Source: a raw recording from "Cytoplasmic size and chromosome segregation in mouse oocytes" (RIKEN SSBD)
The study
The authors artificially halve or double the cytoplasm of mouse oocytes, film them and controls through meiosis I, and ask whether cytoplasmic size affects the acentrosomal spindle and chromosome segregation.

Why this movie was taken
It is one of a collection of live recordings made to compare oocytes of different cytoplasmic size. Whether this oocyte is halved, doubled or a control was not recorded. Left panel: confocal fluorescence, maximum projection of 11 planes 4 µm apart. Markers are not named: green (EGFP channel) is probably spindle microtubules and magenta (mCherry channel) probably chromosomes, both inferred. Right panel: transmitted light, middle plane only. Field 53 µm, 0.119 µm per pixel, so the whole oocyte may not be visible. 162 frames, about 5.17 min apart, 0 to 831.8 min; the stage at time 0 is not recorded. 39 frames are missing and black. Whole-field jumps are probably microscope re-centring. Images are smoothed, with fixed contrast per channel and bleaching uncorrected; the projection hides depth.

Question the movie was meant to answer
How do the spindle and chromosomes behave over time in an oocyte of a given cytoplasmic size, and are the chromosomes aligned if and when anaphase begins?

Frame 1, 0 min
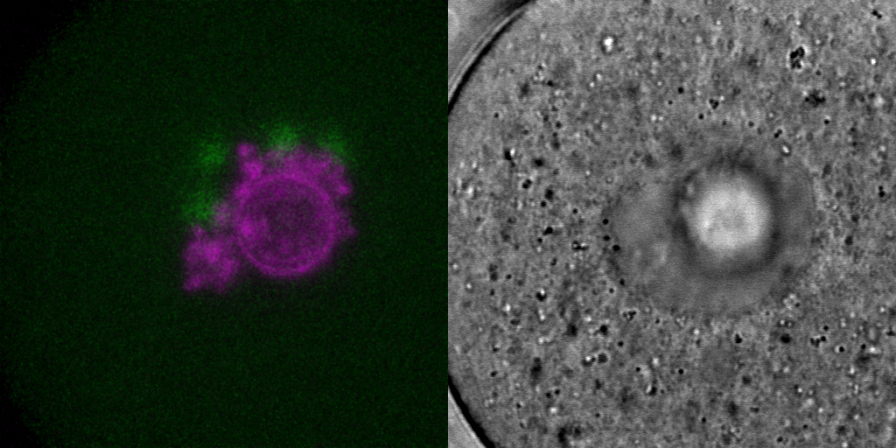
This mouse oocyte is leaving its long prophase arrest at the start of meiosis I, with its nuclear envelope probably still intact although its chromatin is already condensing. The chromatin, probably the mCherry signal, forms clumps that still rim the large nucleolus, about 12 µm across, with one mass set slightly apart. In transmitted light the nucleolus is intact and the nucleus remains a granule-free zone. The diffuse EGFP of the cytoplasm is slightly dimmer over that zone, as expected if the envelope still excludes it. The nuclear outline is uneven and partly faint, but this section may not cut it cleanly.

Mouse oocytes lack centrioles. In other work, many acentriolar microtubule-organising centres and chromatin-driven nucleation build a microtubule ball that later becomes bipolar. Here four diffuse EGFP foci lie along one side of the nucleus, probably early microtubule asters at its surface; no spindle exists yet. The same pairing of EGFP-MAP4 on microtubules with H2B-mCherry on chromosomes is used in similar mouse oocyte recordings (PMC7253481), which supports the inferred markers.

Normally the paired homologues become attached and aligned, the spindle checkpoint permits anaphase, and a small polar body is expelled. The experiment asks whether cytoplasmic volume, which supplies spindle components and dilutes nuclear factors and checkpoint signals, changes spindle form or lets anaphase begin with unaligned chromosomes. This oocyte's size class is not recorded, and the field does not contain the whole cell.

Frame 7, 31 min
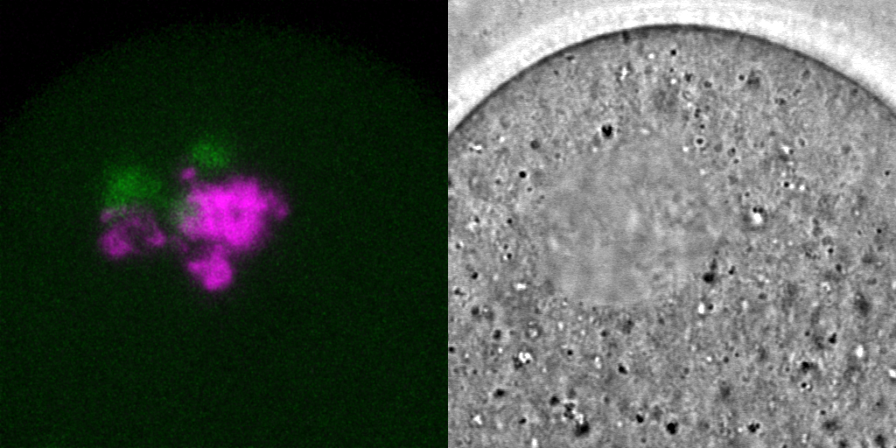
The oocyte breaks down its nuclear envelope abruptly between 26 and 31 min and loses its nucleolus in the same step. A smooth nuclear outline is clear at 10 and 21 min and still visible at 26 min, and until then the diffuse cytoplasmic EGFP stays about a fifth dimmer over the nucleus. By 31 min that difference is gone, so the barrier has failed, and only a mottled, granule-poor zone with a ragged edge remains, which organelles have barely entered. The nucleolus is round at 26 min and gone one frame later. In other work, CDK1 activity drives both events by phosphorylating lamins, nucleoporins and nucleolar proteins.

The chromatin that rimmed the nucleolus, having lost that support, collapses inward into a compact, much brighter mass. Separate clumps remain beside it, and individual bivalents are not resolved. The brightening probably reflects packing, though a focus shift could add to it.

The presumed microtubule asters stay on the same side as four foci through 26 min, with three visible at 31 min and one now touching the chromatin edge; no ball has formed. Nuclear factors can now mix with the cytoplasm, so this is when its volume could start to dilute them.

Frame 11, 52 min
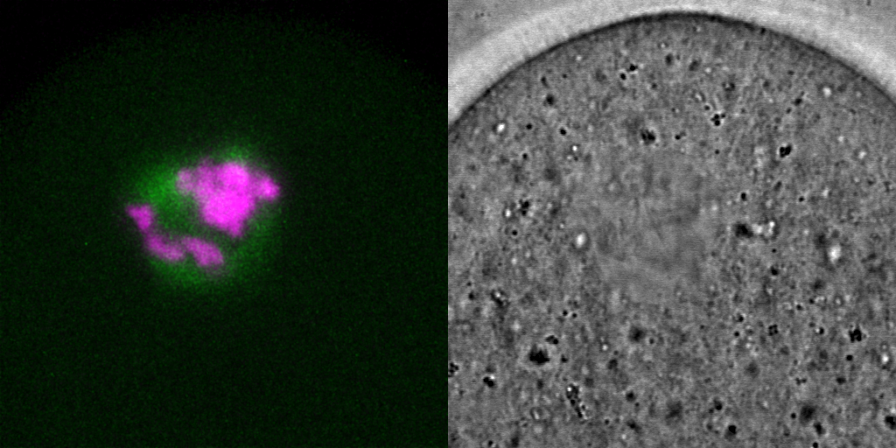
The oocyte begins building its microtubule ball. At 36 min the presumed spindle EGFP signal is still two patches on one side of the chromatin; by 52 min a diffuse haze about 18 µm across surrounds most of it, including the far side that had no asters. With no centrosomes, this spread probably combines growth from dispersing microtubule-organising centres with nucleation near chromatin. In other oocyte studies, Ran-GTP supports the latter. The haze remains uneven, with no poles or axis.

The chromatin reorganises too: the pale, ring-like clump becomes compact blocks strung in an arc, facing the main mass across an EGFP-filled gap. Continued condensation plus microtubules pushing chromosomes toward the ball's surface could explain this, but the projection hides depth, so the arc may partly be viewing angle. Bivalents are still unresolved.

The granule-poor zone shrinks from roughly 21 to 17 µm as organelles encroach, and acquires a streaky texture, perhaps from the assembling microtubules.

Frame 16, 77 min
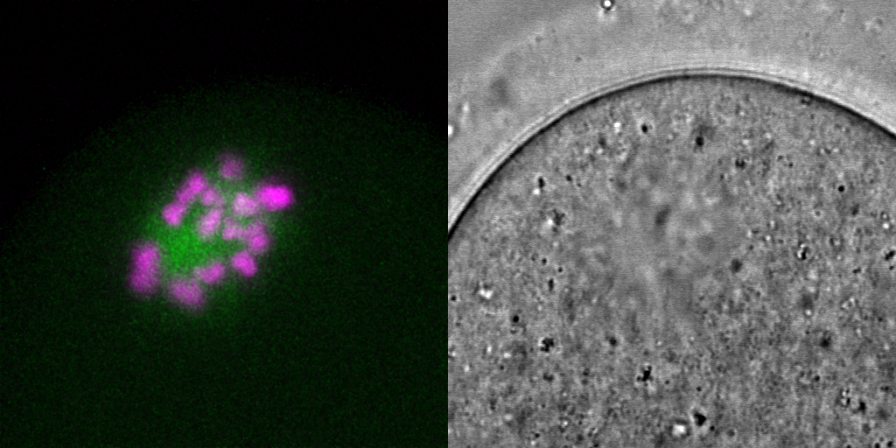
The oocyte individualises its chromosomes as the microtubule ball consolidates, an early prometaphase state. The main chromatin mass is still fused at 62 min but has loosened into blocks by 67 min, the fastest step, and by 77 min roughly 14 bodies can be told apart. They are probably bivalents; mouse oocytes have 20, so some likely overlap in the projection.

The chromosome set spans only slightly more (about 18 to 20 µm), so the mass opens up mainly within its existing territory. The presumed microtubule signal becomes denser in an off-centre core, with many chromosomes around it. Microtubules probably push chromosome arms outward; in other mouse oocyte work, chromosomes move to the ball's surface before forming a belt. There is no belt, plate or pair of poles here yet.

Organelles further blur the granule-poor zone. The chromosomes appear about 5 µm nearer the cortex, but a focus shift could explain this, so I would not call it migration.

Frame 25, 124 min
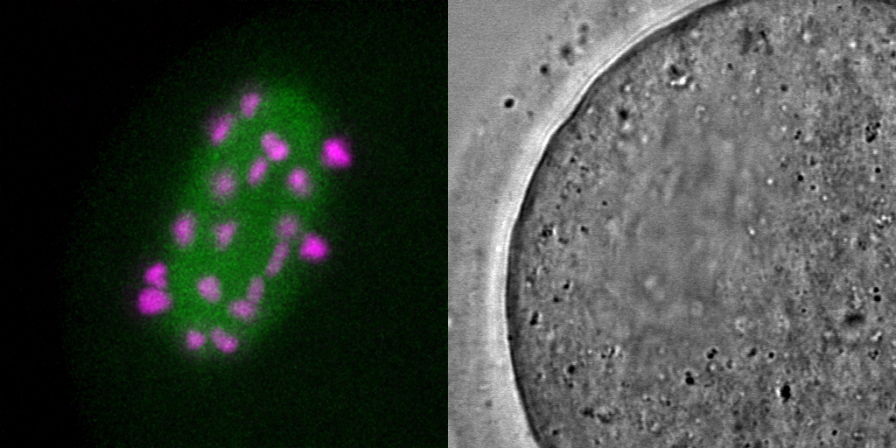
The oocyte turns its microtubule ball into a long spindle while its chromosomes stay scattered along it. Little changes at 83 min; the presumed microtubule mass then grows from about 20 to 30 µm by 103 min and keeps lengthening to about 35 µm by 124 min, while staying roughly 15 to 18 µm wide. The dense off-centre core evens out, and the ends are broad and unfocused. In other mouse oocyte work, kinesin-5 (KIF11) slides antiparallel microtubules to elongate the spherical spindle (PMC12457643), and the steady lengthening fits that. Poles are not marked, so bipolarity is inferred.

The chromosome set is carried out with the spindle only at first: its extent rises from about 20 to 30 µm by 103 min and then holds as the spindle outgrows it. Sliding microtubules could spread the chromosomes early, with congression forces then beginning to hold them back.

About 19 to 20 separate bodies now support the view that these are 20 bivalents, some previously overlapping. They occupy both ends as well as the middle, with some along the outer edge; no belt or plate exists. Several look drawn out along the spindle axis, perhaps from early kinetochore pulling, though stable attachment is unproven.

The granule-poor zone lengthens too, reversing its earlier shrinkage, presumably because the growing spindle excludes organelles.

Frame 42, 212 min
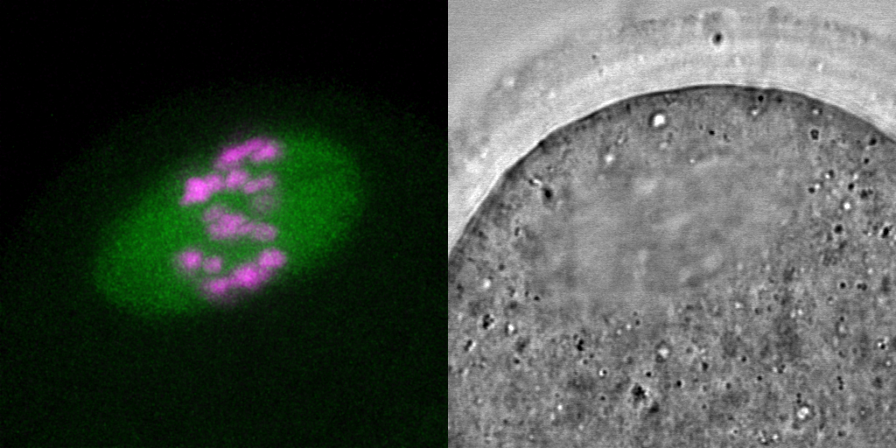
The oocyte gathers its scattered chromosomes toward the middle of the spindle. They still occupy most of its length at 139 min, leave the ends by 165 min, and by 181 min form a loose central band. Their spread along the axis falls from about 28 to 14 µm, while the spindle stays near 34 µm long, so they moved within a spindle of stable length. Two chromosome-poor EGFP halves now support the bipolarity inferred earlier.

Congression probably combines kinetochore pulling with motors such as CENP-E and chromokinesins, which push chromosomes equatorward in other cells. Many bivalents lie stretched parallel to the axis, consistent with tension from opposite poles but not proof of correct attachment. Two outliers remain beside the spindle at 196 min and are no longer separate by 212 min; they may have joined the band or be hidden by projection.

This is late prometaphase, not a tight metaphase plate. The spindle turns in the field, but roughly with the nearby cortex, so the oocyte may have rolled; poleward migration to the cortex is not shown.

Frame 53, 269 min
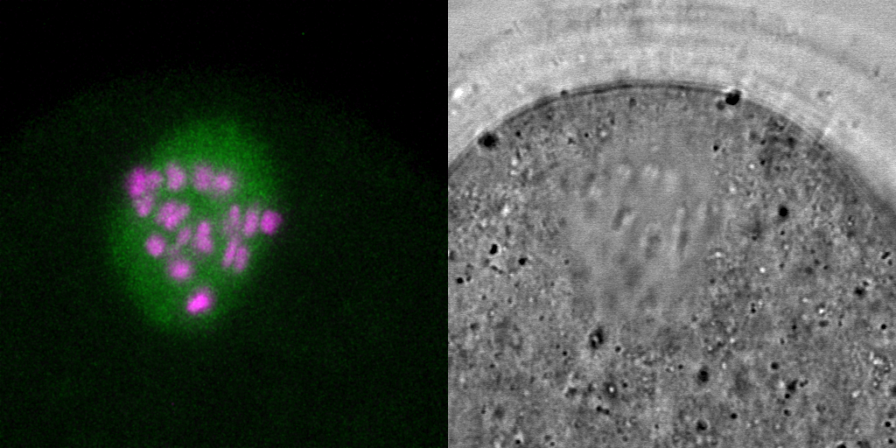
The oocyte shortens its spindle and begins reorienting it, while its bivalents stay in late prometaphase without a tight plate. Most of the shortening comes early: the presumed microtubule mass falls from about 34 to 26 µm between 212 and 238 min and then holds near 26 µm, with its width unchanged at about 18 µm. The chromosome band narrows over the same minutes, to about 11 to 12 µm by 232 to 243 min. Tilting in depth would instead have spread an equatorial band, so much of the shortening is probably real, perhaps as outward microtubule sliding weakens or microtubules are lost at the poles.

The band then loosens to about 16 to 18 µm by 269 min, with one bright chromosome lying toward the deeper pole. Tilt or fluctuating alignment could explain this later spread. Many bivalents still look stretched and two-lobed along the axis, so homologues are probably under tension but paired; there is no anaphase.

The spindle axis turns steadily toward the cortex, from about 70° to 20° off its perpendicular between 222 and 269 min. A speck on the zona stays nearly fixed until about 253 min, so turning of the whole egg coat does not explain it, but the oocyte could roll inside. In other mouse oocytes, actin moves the spindle to the cortex, a possible contributor here; the chromosomes have not moved closer to it.

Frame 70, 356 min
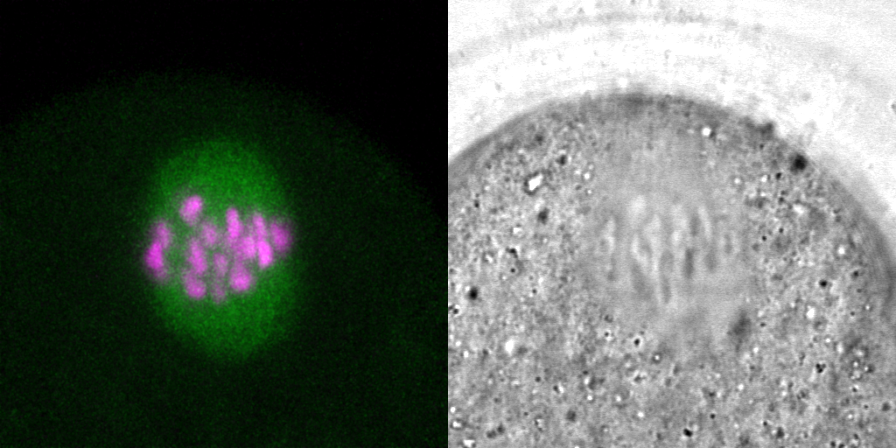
The oocyte is still in late prometaphase, but its bivalents now form a clearer equatorial band across a barrel-shaped spindle. At 284 min they surround fainter ones in a rounded array, as expected if the spindle is tilted in depth. By 356 min many lie parallel and stretched along its axis, probably a more side-on view, so part of the apparent tightening from about 18 to 13 µm is geometric.

Alignment fluctuates: a chromosome lies toward the deeper pole at 269 and again at 310 min, though not necessarily the same one, and the band loosens again at 341 min. Unstable attachments being corrected could cause this, as in other mouse oocytes, but rotation could too.

The spindle stays near 26 µm long even in this view, so the earlier shortening from 34 µm was probably partly real. Its axis swings past and settles nearly perpendicular to the cortex, with the near pole still about 5 µm away: reorientation without clear migration. Homologues have not separated.

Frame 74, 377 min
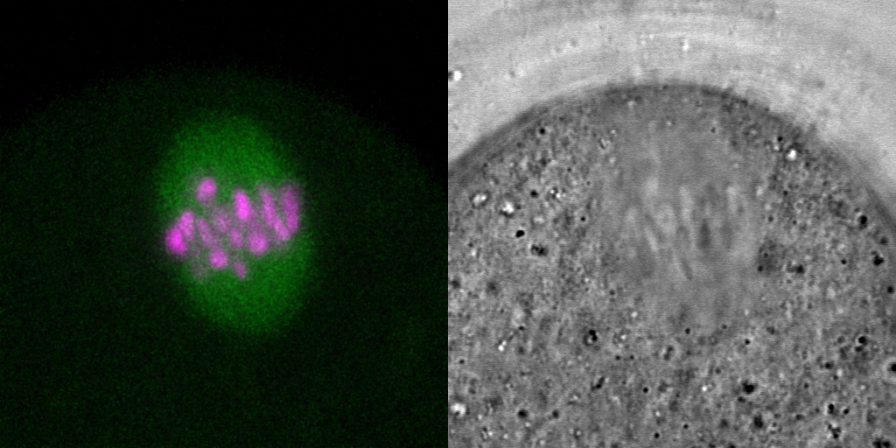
The oocyte holds in late prometaphase: its bivalents stay paired across the spindle equator and still have not settled into a tight plate. Several lie parallel and drawn out along the axis, most clearly at one side of the band, as expected if kinetochores pull toward opposite poles. The band still spans about 12 to 13 µm along the axis. Individual bivalents continue to stray: one lies toward the deeper pole at 362 min and another sits nearer the cortical pole at 377 min. Continued attachment correction could explain this, though the projection prevents tracking each one.

The spindle stays about 26 to 27 µm long and tilts by roughly 10°, with band and bivalents turning together, so it behaves as one connected structure. The near-pole gap appears to narrow from about 5 to 3.5 µm, but the chromosome band hardly gets closer to the cortex. With surrounding organelles also changing, small rotation or refocusing could account for this; migration remains unproven.

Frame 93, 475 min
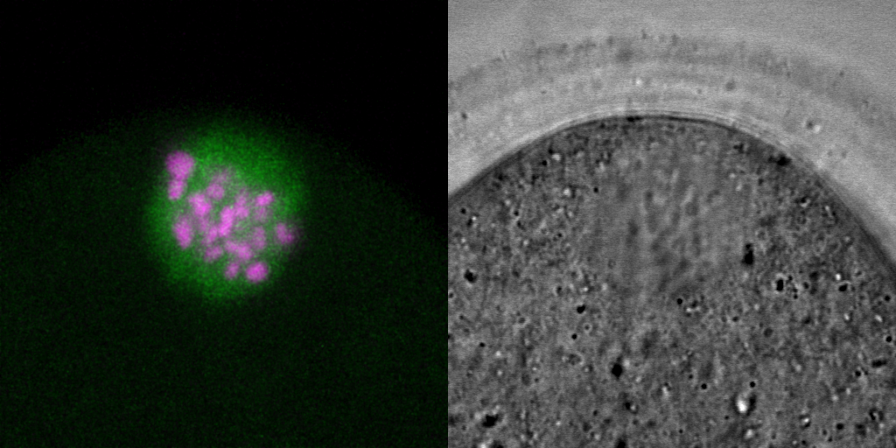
The oocyte stays in late prometaphase, about 7.5 hours after envelope breakdown, with no homologue separation and with at least one bivalent off the equator for long periods. The band loosens from about 11 to 15 µm by 403 min and partly regathers at 424 min. From 429 to 444 min one large, bright chromosome then lies clearly separated on the cortical side, while the spindle is still seen side-on at about 25 µm long. It is probably a truly unaligned bivalent, as incomplete or unstable attachment to one pole would produce. One or two chromosomes remain at that margin through 475 min, probably including the same one.

The spindle later rounds up, to about 23 µm long at 470 min and then about 20 by 18 µm at 475 min, and its bivalents change from parallel rods to short, rounded bodies. Tilting toward the viewer explains both better than shortening or lost tension, so the scattered array at 475 min alone is unreliable evidence of misalignment.

The chromosome mass goes from about 18 to 13 µm below the cortex, approaching over many frames rather than in one jump, with the near spindle end also closer. Tilting about its centre would not do this, so actin-driven migration, as in other mouse oocytes, becomes plausible, although refocusing or rolling could contribute.

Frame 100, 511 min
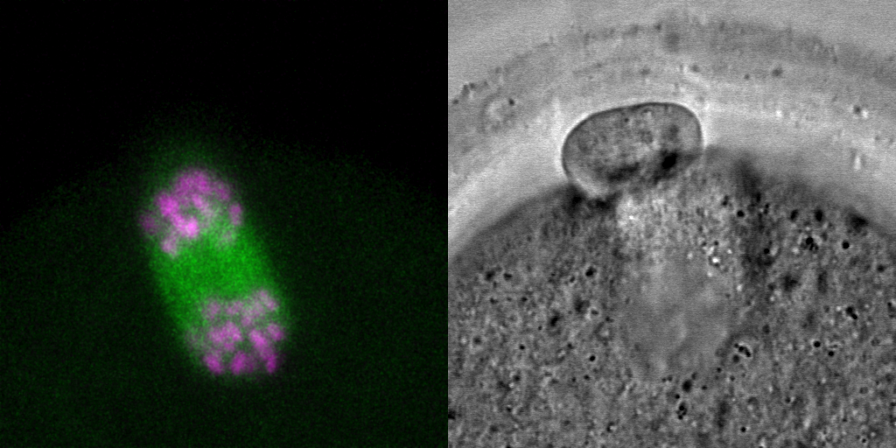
The oocyte enters anaphase I and starts expelling its first polar body, about 8 hours after envelope breakdown. From 486 through 496 min the bivalents form a band about 10 to 11 µm wide across the spindle, with none near the poles; the 475 min outliers merge into its rim, favouring a tilted plate or late alignment. The band loosens at 501 min, perhaps at onset. By 506 min two sets lie about 13 µm apart, and by 511 min about 15 to 16 µm. Separase cleaving arm cohesin, once APC/C activates, normally permits this.

The spindle lengthens first: the presumed microtubule mass goes from about 23 to 30 µm at 506 min and still extends past both sets, although untilting may add to the gain. By 511 min the sets have reached its ends, and the signal concentrates between them in a narrower central spindle, so movement to the poles follows. The two sets carry similar amounts of presumed chromosome signal, within about a tenth, consistent with a roughly equal division. No clear lagging chromosome or bridge appears, but projection could hide one and equal counts are unproven.

The cortex wrinkles and bulges at 506 min, then forms a smooth protrusion about 17 µm wide. Actomyosin contraction or actin pushing the spindle outward could do this. The outer chromosomes are still at its base and the spindle is continuous, so cytokinesis is probably incomplete.

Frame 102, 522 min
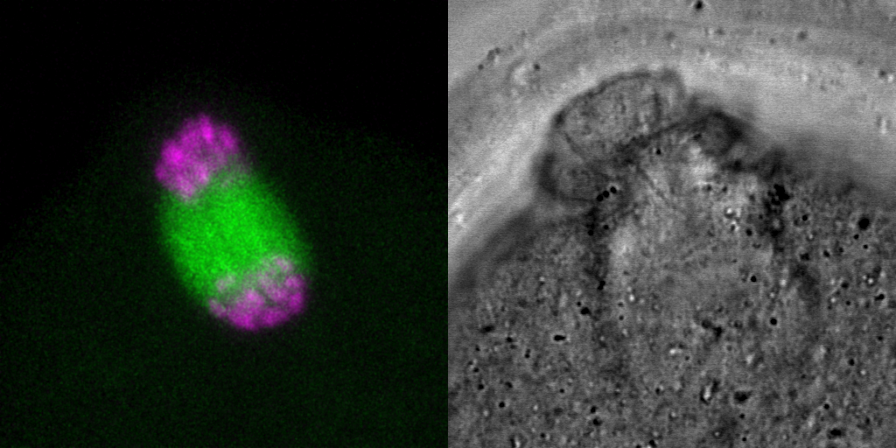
The oocyte is in later anaphase I: separation slows, and the spindle pushes outward into the forming polar body. The two chromosome sets move from about 16 to 17 to 18 µm apart, while their outer ends stay about 26 µm apart. Most of this gain therefore comes from chromosomes packing toward the spindle ends, not from spindle elongation. The sets compact into caps; trailing chromosomes at their inner edges draw closer, and no laggard or bridge is visible between them.

The presumed microtubule signal withdraws from the chromosome-covered ends and becomes much denser between the caps, bulging slightly, probably as polar microtubules are lost and overlapping ones are bundled into a central spindle. In other mouse oocytes PRC1 gathers at this midzone in anaphase I and is needed to complete cytokinesis (PMC7253481); no constriction has pinched the spindle here yet.

The outer set rises from below to slightly above the surrounding cortical level, and the inner set follows, so the spindle seems to move as a unit. In other mouse oocytes, falling CDK1 activity at anaphase onset triggers formin-made F-actin that drives the spindle into the cortex and makes it protrude (PMC6168559). That fits the movement here, although actin is not labelled and refocusing adds uncertainty. The protrusion narrows, then becomes broad and lobed, suggesting the contractile cortex is still remodelling.

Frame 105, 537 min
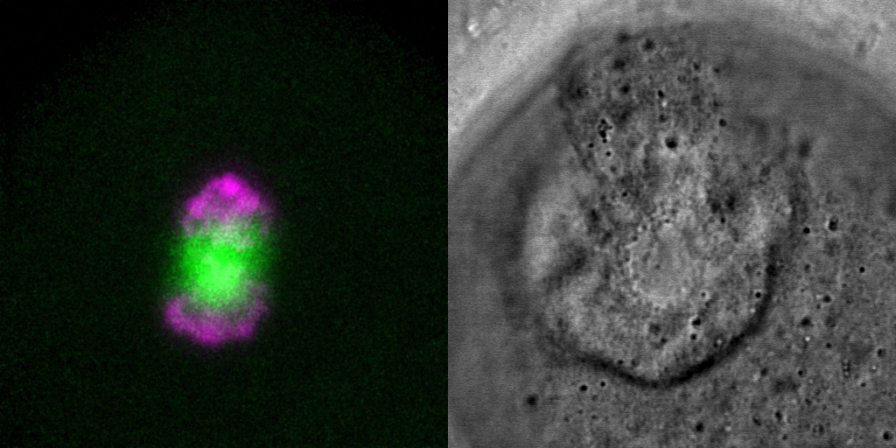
The oocyte is still in late anaphase I and pushing out its polar body, but it probably rolls so that the division axis points partly along the viewing direction. The two chromosome sets appear to approach, from about 18 to 14 µm, while their outer ends go from 25 to 20 µm apart, mostly after 527 min. The protrusion, a smooth granule-containing lobe at 527 min, is replaced by a large scalloped outline overlapping the oocyte. Foreshortening explains both better than chromosomes reversing.

Tilt alone should not narrow the spindle, yet the presumed microtubule signal shrinks from about 15 to 11 µm wide around a bright core about 6 µm across. The central spindle is therefore probably being bundled or squeezed by an ingressing furrow; viewing along its length would add to the brightness. A granule-poor disc at the same place fits an obliquely viewed midzone. Both sets remain connected, so cytokinesis is not shown complete. No discrete laggard is visible, though overlap now hides more.

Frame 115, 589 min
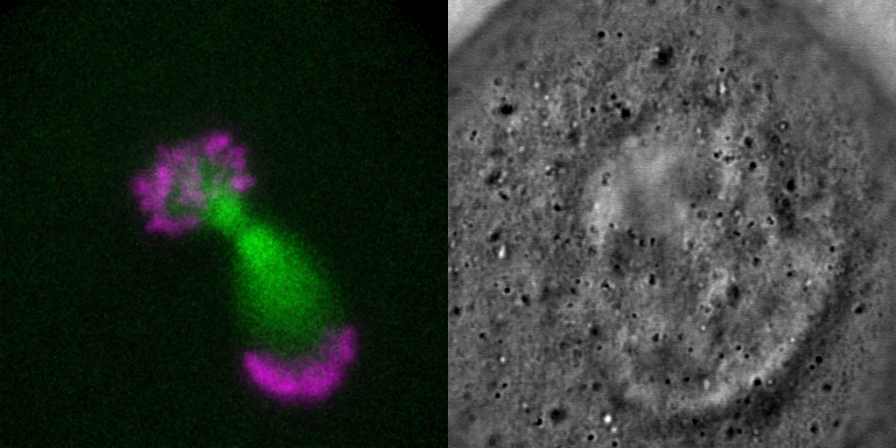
The oocyte completes chromosome separation and squeezes its spindle into a telophase-like bridge. The two sets appear to close to roughly 7–9 µm by 553–563 min, then lie about 15 µm apart at 573 min and 25 µm by 589 min, as expected if the oocyte rolls through a nearly end-on view of the spindle and back. Because projection can only shorten distances, 25 µm, compared with 18 µm at 522 min, shows real elongation (anaphase B), although its timing is hidden. Sliding of overlapping central-spindle microtubules probably drives it.

The presumed microtubules taper to a neck about 3 µm wide, with a faint gap like a forming midbody, so the furrow has probably ingressed deeply; abscission is not shown. The neck lies much nearer one set. That set now looks like a ring of small bodies, probably a cap seen face-on, while the other remains a compact crescent. Overlapping outlines leave it uncertain which set lies in the polar body. No laggard or chromatin bridge is visible between them.

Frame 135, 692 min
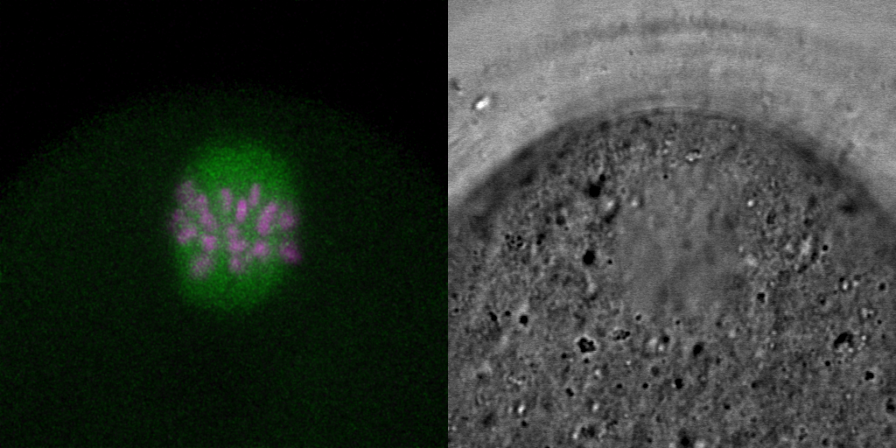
The oocyte goes straight into meiosis II and rebuilds a spindle without re-forming a nucleus. By 599 to 604 min the ring-like set surrounds a microtubule mass, joined to the other set only by a faint thread that is not seen by 620 min. This mass lengthens quickly, to about 29 µm at 610 to 620 min, with chromosomes spread along almost all of it and one at its very end. It then shortens to about 23 µm as they gather into a band by 630 to 641 min. The sequence of elongation, scattering and congression repeats that of meiosis I within about 40 min. In other mouse oocytes the meiosis II spindle also becomes bipolar much faster, supported by cytoplasm rich in factors such as PRC1 (PMC7253481). Rapid CDK1 reactivation, with Mos–MAPK activity, normally keeps chromosomes condensed here.

The crescent set lies beneath the polar body outline, so the ring-like set stayed in the oocyte. The polar body's chromatin does not hold together: clumps enter its side lobes by 620 to 641 min and are widely scattered by 677 min, suggesting failing organisation or fragmentation.

The new spindle is about 20 µm long at 692 min, shorter than the 26 µm of meiosis I, with roughly 18–20 bodies, probably sister-chromatid pairs. Their band is narrowest, about 8 µm, at 641 min and then fluctuates up to about 11 µm; incomplete alignment or tilt could explain this. Spindle and polar body move apart before the field shifts, through spindle drift or cell movement. The spindle lies about 4 to 6 µm from the cortex, roughly perpendicular.

